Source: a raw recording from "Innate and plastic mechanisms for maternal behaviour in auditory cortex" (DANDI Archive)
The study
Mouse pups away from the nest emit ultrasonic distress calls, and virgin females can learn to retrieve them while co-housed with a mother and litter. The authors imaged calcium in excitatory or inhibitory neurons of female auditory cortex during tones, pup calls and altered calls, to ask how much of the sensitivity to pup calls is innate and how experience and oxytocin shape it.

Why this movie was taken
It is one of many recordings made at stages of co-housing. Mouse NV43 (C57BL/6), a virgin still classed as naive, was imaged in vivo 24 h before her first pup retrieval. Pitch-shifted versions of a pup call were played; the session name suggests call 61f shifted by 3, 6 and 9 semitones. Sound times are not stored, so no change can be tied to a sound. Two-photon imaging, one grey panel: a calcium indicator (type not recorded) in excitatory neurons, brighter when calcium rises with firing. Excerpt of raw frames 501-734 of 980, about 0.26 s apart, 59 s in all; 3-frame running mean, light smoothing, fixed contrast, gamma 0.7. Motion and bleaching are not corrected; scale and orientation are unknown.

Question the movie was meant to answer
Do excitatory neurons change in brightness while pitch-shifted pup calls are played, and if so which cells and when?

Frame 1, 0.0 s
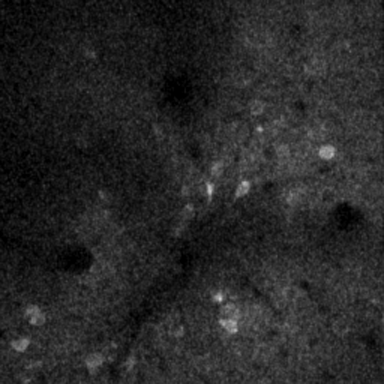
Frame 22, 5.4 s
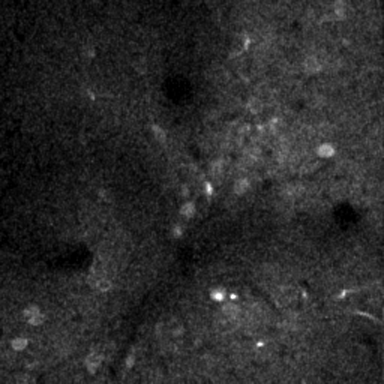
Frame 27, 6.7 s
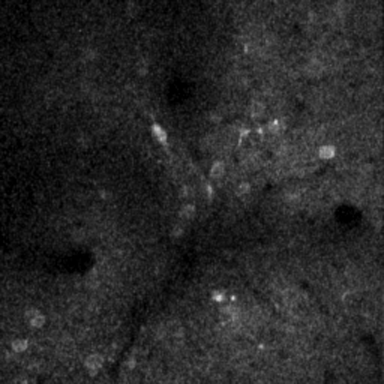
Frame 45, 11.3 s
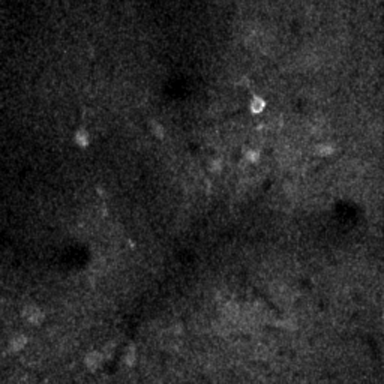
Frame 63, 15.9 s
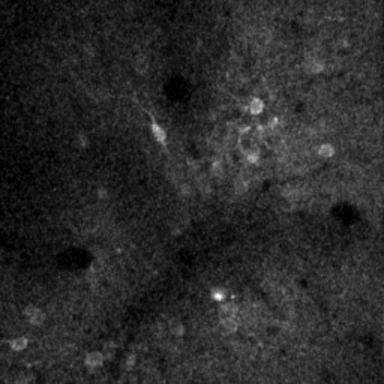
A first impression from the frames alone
A second group of cells and processes recurs about every 20-21 s, out of step with the 10 s volleys. Seen: the neuron called 'right-hand tapered' at 2-3 s, 'below the bright pair' at 23.6 s and 'mid-field ring' at 43.5 s lies in the same place each time, so it is probably one cell with three transients about 20-21 s apart. The spot beside the dark band is bright at about 1.5-5, 22-25 and, weakly, 44-46 s. The left tapered cell and the upper branched process are also visible in or near these windows, though both have extra events (near 29 s and 35-36 s). Each window starts before volleys 1, 3 and 5. Inference: this could be a slow network or arousal-linked fluctuation, every second stimulus cycle, or one input shared by these cells. Slow focal drift is the main alternative, and movement overlaps the end of the third window.

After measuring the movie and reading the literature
Cell and spot co-active, but no 20-second rhythm
In a mouse's auditory cortex a neuron and a small spot near a blood vessel lit up together four times in a minute, but the supposed 20-second rhythm fails because one of the four events had been missed and it does not recur in a second recording of the same tissue, where the pairing itself is much less certain.

The tests the claim most needs, windows outside the excerpt and pupil, movement and sound times, cannot be run. Those that can be run go against the rhythm.

The first reader saw cells and processes in the auditory cortex of a not-yet-retrieving female that seemed to recur every 20-21 s, between the 10 s volleys.

What is seen: one registered neuron brightens at 2.3, 23.6 and 44.3 s with a compact spot at the edge of the dark band. 4 of its 5 peaks have a spot peak within 1.3 s, well above chance, and dropping any one episode leaves the correlation at 0.66-0.81. Focus, shift and vessel-contrast measures do not track it.

The rhythm fails. Both structures also fire at 14.1 s, so gaps between the neuron's four larger events are 11.8, 9.5 and 20.7 s. Random events give as high an autocorrelation in about a third of simulations. In favour of the reader, three random events are as evenly spaced in only 2.5% of draws, before allowing for choice among cells. Eight of 60 automatic regions show a 20 s peak, but five of these fire at several of the 10.24 s volley times. A 59 s excerpt holds fewer than three such cycles.

rec_15981034 is the same field (image correlation 0.85). Nothing there recurs at 20-21 s. The pairing is only weakly supported: the traces correlate at 0.70, and the pair ranks 4th of 1,740 automatic pairs by its weaker movie, but only 2 of 4 neuron peaks coincide with spot peaks, as chance would give, and without one episode r falls to 0.28 (p=0.053). The spot's link to a neighbouring soma holds better (0.43 without that episode). The left tapered cell drops out (-0.05), and the branch is weak.

Best reading: irregular ongoing activity shared by one neuron and one spot, largely apart from the volleys. I claim no wider group. Volleys start 0.5-1.0 s after raw frames divisible by 40 in 6 of 6 main cycles, from which I infer the sound schedule. Late-trial firing fits 4 of 5 main onsets but 1 of 4 in the repeat. Cause and mechanism are untested, and the spot may be a process of either nearby cell.

The source paper could not be opened; the record does not mention this. Correlated groups in spontaneous activity of awake mouse auditory cortex are published (PMC6968873), as is the separation of ongoing from sound-evoked assemblies (PMC9534770). Nothing new is left beyond one small example.

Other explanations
1. Slow arousal/network cycle of about 20 s: 7%. For: neuropil rises near 2 and 23 s; near-equal large gaps (2.5% by chance). Against: the 14.1 s event; 0 of 1 same-field repeats; correlation survives background regression. Needs pupil/movement data, not stored.
2. Every second stimulus cycle: 3%. Against: event at 14.1 s, no RT event near 33.5 or 54 s, none at 20-21 s in the repeat.
3. Late or rebound firing locked to the inferred 10.24 s trial: 10%. For: 4 of 5 main RT onsets fall 7.4-9.0 s after the inferred sound (chance about 0.01-0.02, chosen after looking). Against: the fifth at 4.1 s; in the repeat only 1 of 4 falls there (3.8, 4.1, 5.9, 8.2 s), and spot onsets occur at 0.5 and 1.3 s. Sound times are not stored.
4. Focus drift or movement: 2%. Against: near-zero correlations in both movies (repeat focus index 0.02 RT, -0.04 spot).
5. RT and spot are two parts of one neuron: 13% as the whole explanation of the pairing. For: zero lag, r about 0.7. Against: 2 of 6 main and 6 of 8 repeat spot peaks lack an RT peak. The spot may instead be a process of the neighbouring soma below190. Needs a z-stack.

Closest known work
Nearest: PMC6968873 (opened, targeted passages): two-photon GCaMP6s of spontaneous activity in awake mouse auditory cortex; correlated, spatially compact modules and a small stable core over days. Same: correlated cells in ongoing activity of this area. Differs: many cells, 4 mice, spontaneous recordings, no pup calls. Left as new: nothing beyond one further example in a co-housed virgin.
PMC9534770 (opened, targeted passages): ongoing assemblies recur in awake mouse auditory cortex and differ from sound-evoked ones. Same: a co-active pair apart from the volley. Differs: known sound times, population statistics.
PMC8376248 (opened, targeted passages): stable and transient ensembles in visual cortex; some neurons tuned to inter-stimulus periods.
PMC6458908 (opened, targeted passages): infraslow firing tied to arousal; bears on rival 1.
PMC8387235 (opened, targeted passages): co-housing study with single units and photometry; does not show this.
PMC12685297 (opened): holographic stimulation of auditory cortex; not this.

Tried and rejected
20-21 s period: not supported (missed 14.1 s event, random-event simulations, 0 of 1 same-field repeats). Focus and lateral motion: not supported by any measure. Shared neuropil: correlation survives regression (the strongly negative volley correlations after regression are not interpreted; regression can create them). Four-member group: left tapered cell dropped, branch weak. My earlier wording that co-activity clearly 'repeats' in the second movie was withdrawn after checks. Not testable: windows at -17 and 64 s (frames not supplied), pupil, movement, sound times, depth. The baseline NV43 movie did not match the field (correlation at most 0.25).
Processing: the 3-frame mean spreads events by about 0.8 s and can raise trace correlations, but circular shifts keep that smoothing and it cannot make separate events or gaps of 9-21 s. One imaged plane may make processes of one cell look separate. The 59 s excerpt can produce an apparent 20 s rhythm, since it holds fewer than three full cycles; this is the likeliest source of the claim.

